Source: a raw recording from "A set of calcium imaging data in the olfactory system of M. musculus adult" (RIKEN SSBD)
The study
In vivo two-photon GCaMP imaging at several levels of the adult mouse olfactory system, comparing activity during nasal airflow (natural breathing, artificial sniffing or continuous flow) and during odors at several dilutions.

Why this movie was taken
It is one trial of a series pairing benzaldehyde or valeraldehyde with periodic or continuous airflow. Here: valeraldehyde 1:100 with periodic airflow, one artificial sniff per 0.6 s (odor, dilution and airflow inferred from labels, airflow also from the series' signals). Another trial has the same caption. Filmed: olfactory bulb of a living mouse, mitral/tufted cells (dendrites in glomeruli, inferred); GCaMP variant not recorded. Both panels show the same 509 x 24 µm strip, 0.66 µm per pixel. Top, gray: fluorescence, fixed contrast, lightly smoothed. Bottom: dF/F against the mean of 47-52 s, 4 µm blur: black no change, red +30%, yellow +80%, white +150% or more, blue -25%, cyan -50%. 207 frames, 0.106 s apart, each the mean of 3 scans, cover 47.0-68.8 s of a 76 s recording. Stimulus times are not recorded; onset near 54 s is inferred from sampled trials of the series, and offset is unknown. No motion or bleaching correction, and detector offset not subtracted. The recording was not chosen for its content and may be uneventful.

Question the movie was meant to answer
Does fluorescence along the strip change around the odor period or with the sniff cycle, and if so where, when and in which direction?

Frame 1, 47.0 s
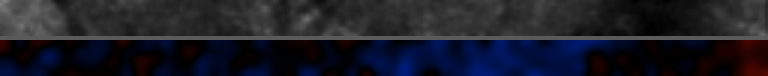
Mitral and tufted cells, the output neurons of the olfactory bulb, each send an apical dendrite into one glomerulus, where its tuft receives glutamate from sensory axons that all express the same odorant receptor. Periglomerular and short-axon cells inhibit that exchange, so a glomerulus can be driven or suppressed. GCaMP reports the dendritic calcium that follows synaptic input and spiking, smoothed over hundreds of milliseconds by its own kinetics. In other work, airflow alone can drive bulb activity, because many sensory neurons also respond to pressure. Here artificial sniffs every 0.6 s probably provide such a rhythm, sampled about six times per cycle, and valeraldehyde should be added near 54 s.

This frame precedes the inferred odor onset. The tissue shows mottled neuropil with a brighter patch at one end; a dim gap toward the other end may be a vessel or a space between glomeruli. Calcium is not uniform: a stretch of roughly 150 µm, wide enough for one or two glomeruli, sits modestly below its own 47-52 s mean, while tissue beyond the dim gap, at the strip's end, sits modestly above it. Elsewhere the deviations are small and patchy, as expected from noise. The low stretch could be a trough of a sniff-locked rhythm, slow spontaneous drift or brain motion; one frame cannot separate these.

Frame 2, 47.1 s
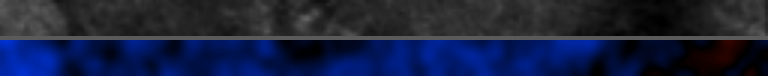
Calcium signal falls below its 47-52 s mean along nearly the whole strip within a single 0.1 s step. The stretch that was already low falls slightly further, to about 11% below, and the deficit now reaches the brighter patch at the opposite end, which goes from near its mean to about 16% below it. Only the tissue beyond the dim gap is still marginally above its mean. This weakens the idea of one or two glomeruli being inhibited on their own, because the decrease spans several glomerular widths.

A shared trough of airflow-driven activity is the likelier reading, with mitral and tufted dendrites clearing calcium together between sniffs. Sideways brain movement explains it poorly: the patch dims while its edge and its internal texture stay in place, and the bright spots near mid-strip do not shift. A small change of focal plane is harder to exclude, and recurrence every 0.6 s would not settle that alone, since airflow or breathing can also move the brain rhythmically.

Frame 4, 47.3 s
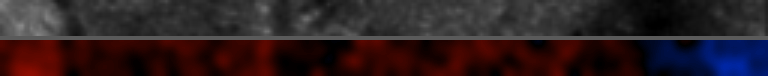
Mitral and tufted dendrites along most of the strip swing from below to above their 47-52 s mean within about 0.2 s, passing through an intermediate level, so the broad deficit was brief. The brighter patch swings most, from about 16% below to about 12% above. The tissue beyond the dim gap does the reverse, falling from near its mean to about 10% below.

One possible reading is sniff-driven glutamate release loading most tufts with calcium, while a glomerulus with a different latency is still decaying or inhibited. In other work, glomeruli do differ in sniff phase, and some tufted cells are phasically suppressed by inhaling clean air alone (PMC6597857).

Sideways movement is a poor rival: bright spots at mid-strip hold their positions, and those beyond the gap dim roughly where they are. A focal shift could still contribute. Half a cycle cannot establish a 0.6 s rhythm, and this precedes the inferred odor onset.

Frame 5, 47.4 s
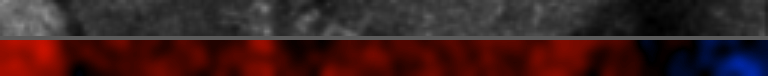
Mitral and tufted dendrites keep gaining calcium, most clearly in the brighter patch, whose signal climbs from about 12% to about 20% above its 47-52 s mean. The tissue bordering the dim gap also rises, while mid-strip stays modestly and patchily elevated, near 10%. Beyond the gap, the deficit shrinks near the gap but persists at the strip's end, so that tissue still runs opposite to the rest.

Fine texture inside the brighter patch stays in place as its signal rises, which makes sideways movement a poor explanation for this step; a small focal shift remains possible. If the rise is neural, sensory axons excited by airflow are probably still releasing glutamate, or the indicator is still catching up with input that has already ended. The rise has now lasted about 0.3 s since the low point, roughly half a sniff cycle, so a sniff-locked rhythm would predict a decline soon and another trough near 47.7 s.

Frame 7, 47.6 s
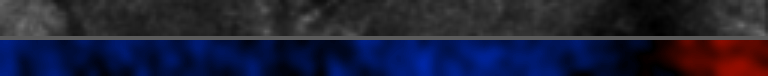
Calcium in the mitral and tufted dendrites reverses as a sniff-locked rhythm predicted, passing near the 47-52 s mean at 47.5 s and reaching about 6-10% below it along most of the strip by 47.6 s. The tissue between mid-strip and the gap reaches its mean first, while the brighter patch is still slightly raised, then both fall together. Beyond the dim gap, the tissue again does the opposite, rising from a deficit to about 13% above its mean.

If this is neural, most tufts are probably clearing calcium after airflow-driven input, while a glomerulus beyond the gap is loading at another sniff phase. The brighter patch loses about a quarter of its fluorescence in 0.2 s, which would need input to stop abruptly and a fast indicator. Bright spots beyond the gap intensify where they already were, so tissue is not simply sliding through the strip, though a small focal tilt remains a rival. A second low phase about 0.5-0.6 s after the first suggests periodicity, but this is only one cycle, before the inferred odor onset.

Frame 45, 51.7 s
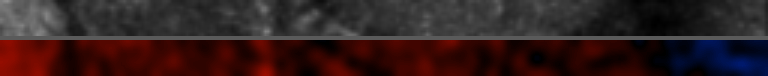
Airflow with no odor yet still accompanies a steady rhythm in the mitral and tufted dendrites, and no slow build-up or adaptation is evident. Pulses have recurred every 0.60 s since the start, matching the artificial sniff. Over the latest cycle, calcium signal along most of the strip falls from above its mean at 51.0 s to a trough at 51.2-51.3 s and is high again at 51.6-51.7 s. In trials of the same field with continuous airflow, this pre-odor rhythm is essentially absent, which ties it to the airflow pulses.

The brighter patch swings most, from about 19% below its mean to about 15% above. It lags the tissue nearer the dim gap by only about 0.04 s, while the tissue beyond the gap peaks roughly half a cycle away from both.

Differing glomerular latencies, or suppression by each sniff beyond the gap, could explain this. Patch and gap edges keep their positions within about 2 µm through the cycle, so sideways motion cannot supply the rhythm. An airflow-linked focal tilt is less easily excluded, particularly beyond the gap, where texture varies most with phase. This cycle is the baseline against which valeraldehyde must be judged.

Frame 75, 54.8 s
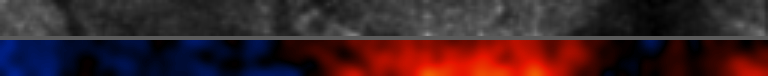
A local calcium rise now breaks from the shared rhythm, probably the first valeraldehyde response. Mitral and tufted dendrites completed an ordinary cycle, with a trough at 54.3 s and a high phase at 54.5-54.6 s, and were near their mean at 54.7 s. By 54.8 s the brighter patch and its neighbours have dropped below their mean on schedule, but tissue between mid-strip and the dim gap rises to about 20-35% above its own.

Its core, about 100 µm wide, is somewhat wider than a typical mouse glomerulus (median effective diameter 78 µm, PMC12686850), so one large glomerulus or parts of two could lie in it; weaker flanks suggest a neighbour or scattered neuropil signal. Fine texture brightens in place, and the rise opposes the usual phase, so focal movement explains it poorly. Sensory axons carrying valeraldehyde-sensitive receptors are probably releasing glutamate onto these tufts.

Beyond the gap, a rise of about 10%, up to 20% at the very end, is within the usual antiphase swing, so it is not an odor response on this evidence. This is one 0.1 s step; persistence through the next sniffs would confirm it.

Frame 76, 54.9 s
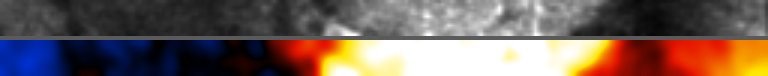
Valeraldehyde-driven input now clearly recruits the mitral and tufted dendrites between mid-strip and the dim gap. In one 0.1 s step, their calcium signal climbs from roughly 20-35% to about 150% or more above its mean, more than ten times the pre-odor swing. Fine texture brightens in place, so focal movement cannot account for most of this. Sensory axons are probably releasing glutamate in a synchronous volley, with dendritic spiking and perhaps external tufted cells amplifying it.

The stretch above 75% now spans about 180 µm, more than two typical glomerular diameters, so two or more adjoining glomeruli are likely, although they rise together and no internal boundary separates them. Its steep border toward mid-strip suggests a receptor-specific boundary: the tissue past it stays near or slightly below its mean, and the brighter patch remains about 16% low, as its ordinary trough predicts, so inhibition need not be invoked.

Beyond the gap, tissue reaches roughly 35-75%, far exceeding its usual antiphase swing, so a weaker odor response is now plausible there, though scattered fluorescence may contribute.

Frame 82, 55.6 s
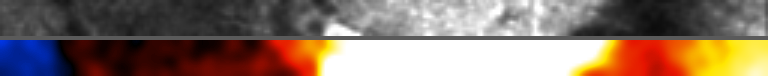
Valeraldehyde drive is now a sustained response with pulses on top. Mitral and tufted dendrites between mid-strip and the dim gap hold calcium near or above 150% throughout, at the scale's limit. Their raw fluorescence is strongest around 55.0-55.3 s, sags by 55.5 s and recovers at 55.6 s, about one sniff after the first surge. Each sniff probably brings a fresh glutamate volley before dendritic calcium clears and GCaMP decays. However, similar odor-period pulses occur in a trial of this field given valeraldehyde with continuous airflow, so pulsed odor delivery may set part of this rhythm.

Beyond the gap, signal climbs to roughly 90-140%, falls to about 50%, then rebounds. It now rises and falls with the responding dendrites rather than opposing the rest of the strip, which supports a real, weaker odor response and makes focal movement insufficient. The gap's rise, up to about 40%, may be scattered light.

The steep border toward mid-strip holds. The brighter patch keeps its rhythm but peaks near 9%, below its pre-odor range of 11-22%; lateral inhibition is possible, but one cycle cannot establish it.

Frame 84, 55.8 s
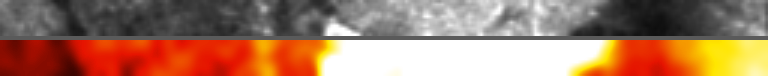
Mitral and tufted dendrites outside the strongest response enter another sniff-locked high phase, and some now load more calcium than before odor. Between the brighter patch and the steep border, signal climbs from about 8% to 23% at 55.7 s and 34% at 55.8 s, highest, at 40-65%, around the bright spots near the border. This exceeds the pre-odor peaks of about 9% there, so weak valeraldehyde input probably adds to the airflow rhythm. Scattered light alone fits poorly, because the rise continues while the main responders already dim in the raw signal.

The brighter patch recovers from about 20% below its mean at 55.5 s to 17% above, an ordinary pre-odor peak, so nothing in this cycle calls for lateral inhibition there.

The main responders stay near or beyond the scale's limit. Beyond the gap, calcium peaks at 55.7 s and slips slightly by 55.8 s, suggesting an earlier sniff phase than mid-strip.

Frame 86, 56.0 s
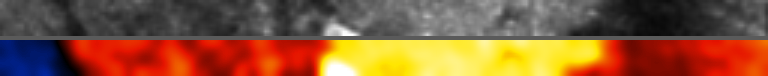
Valeraldehyde-responsive mitral and tufted dendrites are now between pulses of input and lose calcium signal faster than new input replaces it. Between the steep border and the gap, signal falls from beyond the 150% limit to roughly 75-115%. Bright texture dims in place, so declining glutamate input and calcium clearance probably dominate. A small, very bright structure at the border stays near or above 150%, perhaps a strongly active dendrite or cell body.

Beyond the gap, calcium drops from about 90% to 30%, again in step with the main responders.

Mid-strip tissue peaks at 38% at 55.9 s, a step later than the brighter patch, and declines only to about 28%, while the patch falls from 17% above its mean to about 10% below. Before odor these regions fell together, so mid-strip's persistence strengthens the case for weak odor drive. The brighter patch has had one low odor-period peak and one of ordinary height, so lateral inhibition is not yet supported.

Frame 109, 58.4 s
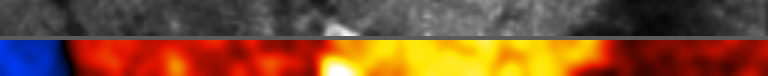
Valeraldehyde drive persists about 4 s after the response began, still arriving as one calcium pulse per 0.6 s cycle, with signs of weakening. The main responders climb from roughly 85% at 57.8 s to or past the 150% limit at 58.0-58.1 s, then fall to about 75% by 58.4 s. This rise, faster than the decay, fits a brief glutamate volley followed by calcium clearance and GCaMP decay. Their raw pulse peaks have declined steadily, and beyond the gap pulses now average 88%, against 113% for the first; sensory-axon adaptation, presynaptic inhibition or odor depletion could explain this.

Mid-strip dendrites stay above their mean throughout, peaking near 30% around 58.3 s as the main responders fall, about 0.15-0.2 s later. This phase strengthens weak valeraldehyde input over scattered light.

The brighter patch has peaked only 7-8% above its mean in every cycle since 56.4 s, less than half its pre-odor average, with troughs slightly deeper, near 22% below. A repeat of this trial shows the same reduction, which favours odor-linked suppression over chance drift. In other work, calcium suppression in these cells usually accompanied reduced glutamate input (PMC8059884), so weaker sensory drive may matter more than direct inhibition. The small structure at the border stays near or beyond the scale's limit at every phase.

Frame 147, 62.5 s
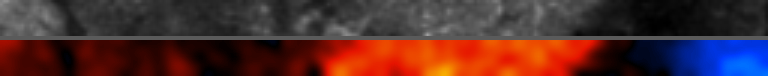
Valeraldehyde drive collapses in this interval, probably because the odor ends or strongly declines, though its offset is unrecorded. The main responders keep pulsing near the scale's limit, with slowly shrinking raw peaks, until a last pulse at 60.6 s; their calcium then falls in about 0.8 s to its pre-odor mean by 61.4 s. For about a second they show only an ordinary small pulse at 61.8 s and an ordinary trough, about 8% below the mean, at 62.0-62.1 s. At 62.4 s calcium jumps to about 50% above it, exceeding the pre-odor rhythm, so residual odor or altered excitability probably adds to airflow-driven glutamate release. The border structure rejoins its surroundings after outlasting them slightly.

Beyond the gap, dendrites cross below their mean near 61.0 s and then stay about 25-30% down throughout the cycle. A repeat trial and a continuous-airflow valeraldehyde trial show this lasting deficit and benzaldehyde trials do not, so post-odor suppression fits better than focal drift.

Mid-strip elevation outlasts the main response, still 15-20% at 61.6-61.8 s, then fades, suggesting slower clearance or lingering weak drive. The brighter patch again peaks at about 12-13%, closer to its pre-odor range, which argues against bleaching and fits release from suppression.

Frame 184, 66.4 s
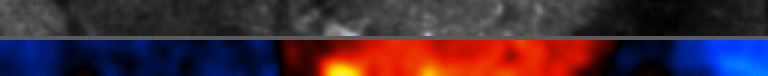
Airflow-locked pulses in the main valeraldehyde responders regain strength over the first three cycles, from about 50% at 62.4 s through 74% and 86% to 91% by 64.2 s, and then hold steady. Their mitral and tufted dendrites now cycle from roughly 15-20% above the pre-odor mean to about 90%. This is enhancement well beyond the pre-odor rhythm, not mere recovery from a dip, because calcium after the odor had returned to its baseline range and never fell clearly below it. In a continuous-airflow valeraldehyde trial the same dendrites show no such pulses but a smooth late rise to about 25%, so airflow pulses pace the large swings while something slower raises excitability or input. Lingering odor, recovery from adaptation or waning inhibition could do that.

The border structure again outlasts its neighbours, holding about 45-65% in troughs and reaching 115-130% at peaks. Prolonged firing in one dendrite or cell is plausible, but a local focal change cannot be excluded.

Mid-strip dendrites have lost their odor-period elevation and late peak, swinging only about 5-10% around their mean. The brighter patch resumes roughly its pre-odor swing. Beyond the gap, a deficit averaging 20-30% persists through every phase, now with a small pulse in step with the main responders in place of the earlier antiphase swing; that change of phase fits lasting suppression with some scattered light.

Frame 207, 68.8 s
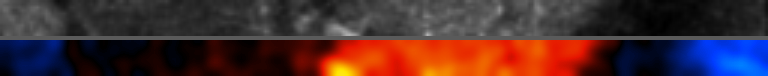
Mitral and tufted dendrites that responded to valeraldehyde end the movie still driven by each sniff more strongly than before odor, with no further growth and at most a slight decline. Their calcium jumps from about 28% to 71% above the pre-odor mean in one 0.1 s step, peaks near 80% at 68.4 s, decays to roughly 12% by 68.7 s, then begins the next rise. This quick rise and slower fall again fit a brief glutamate volley followed by clearance and GCaMP decay. Residual odor or lasting excitability could enlarge the airflow response.

The border structure falls to about 40% in the last trough and peaks near 100%, slightly lower than before, so its prolonged activity may be easing.

Mid-strip dendrites stay within about 10% of their mean through most cycles, while the brighter patch cycles from about -20% to +15-20%, in near synchrony with the main responders. Beyond the gap, the deficit averages 20-30% and never lifts, with only a small pulse in step with the responders. The patch rhythm continues unchanged while the antiphase pulse is gone, so a rhythmic focal tilt alone did not produce that pulse; a suppressed glomerulus beyond the gap is the simpler account, although slow focal change in that dim tissue could add to it.

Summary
Mitral and tufted dendrites receive glutamate from olfactory sensory axons in glomeruli, and GCaMP reports the resulting calcium. From 47 to 54.7 s, before odor, calcium signal cycled every 0.60 s, mostly within about 20% of its mean. The tissue beyond the dim gap ran nearly in antiphase. Continuous-airflow trials of the same field lack this rhythm and structures do not shift sideways with it, so airflow-driven input is likely, with some focal movement possible.

At 54.8-54.9 s, dendrites between mid-strip and the gap rose to about 150% or more above their mean, consistent with synchronous input from valeraldehyde-sensitive axons. A steep border confined the strongest response to about 160-180 µm, perhaps two or more glomeruli. Weaker responses appeared beyond the gap and, more slowly, in mid-strip. Pulses every 0.6 s rode on the elevation and weakened gradually until the last at 60.6 s.

The elevation then fell to baseline by about 61.4 s, probably after odor offset. An interval of ordinary, small pulses lasted to about 62.2 s; enlarged pulses then grew over three to four cycles and held near 80-90%. The tissue beyond the gap stayed below its mean from 61.0 s onward.

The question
The movie answers this well for where and in which direction calcium changes, less so for why. Fluorescence rises strongly between the steep border and the gap at 54.8-54.9 s, stays raised to about 61 s, and pulses every 0.6 s. Mid-strip rises 12-38%, peaking about 0.17 s after the main responders. Beyond the gap, calcium rises to about 75-115% at pulse peaks, then sits 20-30% below baseline (61.4-68.8 s). The brighter patch keeps cycling, but its peaks fall from 17% to about 8% in most odor cycles and return to 15% afterwards.

Pre-odor cycling matches the sniff and follows the airflow mode. Odor-period pulses also occur with continuous airflow, so pulsed odor delivery may share in them. Odor timing is unrecorded. The main features recur in a second valeraldehyde trial of this field.

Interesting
1. After calcium returns to its baseline range, the main responders pulse far more strongly than before odor. A repeat trial shows this too; with continuous airflow the same dendrites instead rise smoothly to about 25%. Residual odor, or lasting sensitization of airflow-driven release, could explain it. The enlargement is clear; its cause is not. Tests: photoionization measurement of odor at the nose, longer recordings, and presynaptic imaging of sensory axons.

2. Tissue beyond the gap switches from odor excitation to a lasting deficit, and its antiphase sniff pulse disappears. All three valeraldehyde trials examined show the deficit; neither benzaldehyde trial does. Post-odor inhibition or loss of tonic input therefore fits better than drift. Confidence is moderate, because the tissue is dim and measured without offset subtraction. Tests: a calcium-independent red reference, volumetric imaging, and local GABA receptor block.

3. Mid-strip dendrites peak later than the main responders, while the brighter patch has smaller peaks during odor. Both recur in the repeat trial. Different glomerular latencies, and reduced sensory input or lateral inhibition, could produce this. Confidence is good for the delay and the smaller peaks, low for the mechanism. Tests: faster motion-corrected imaging aligned to recorded sniffs, dilution series, glutamate imaging, and silencing of short-axon cells.

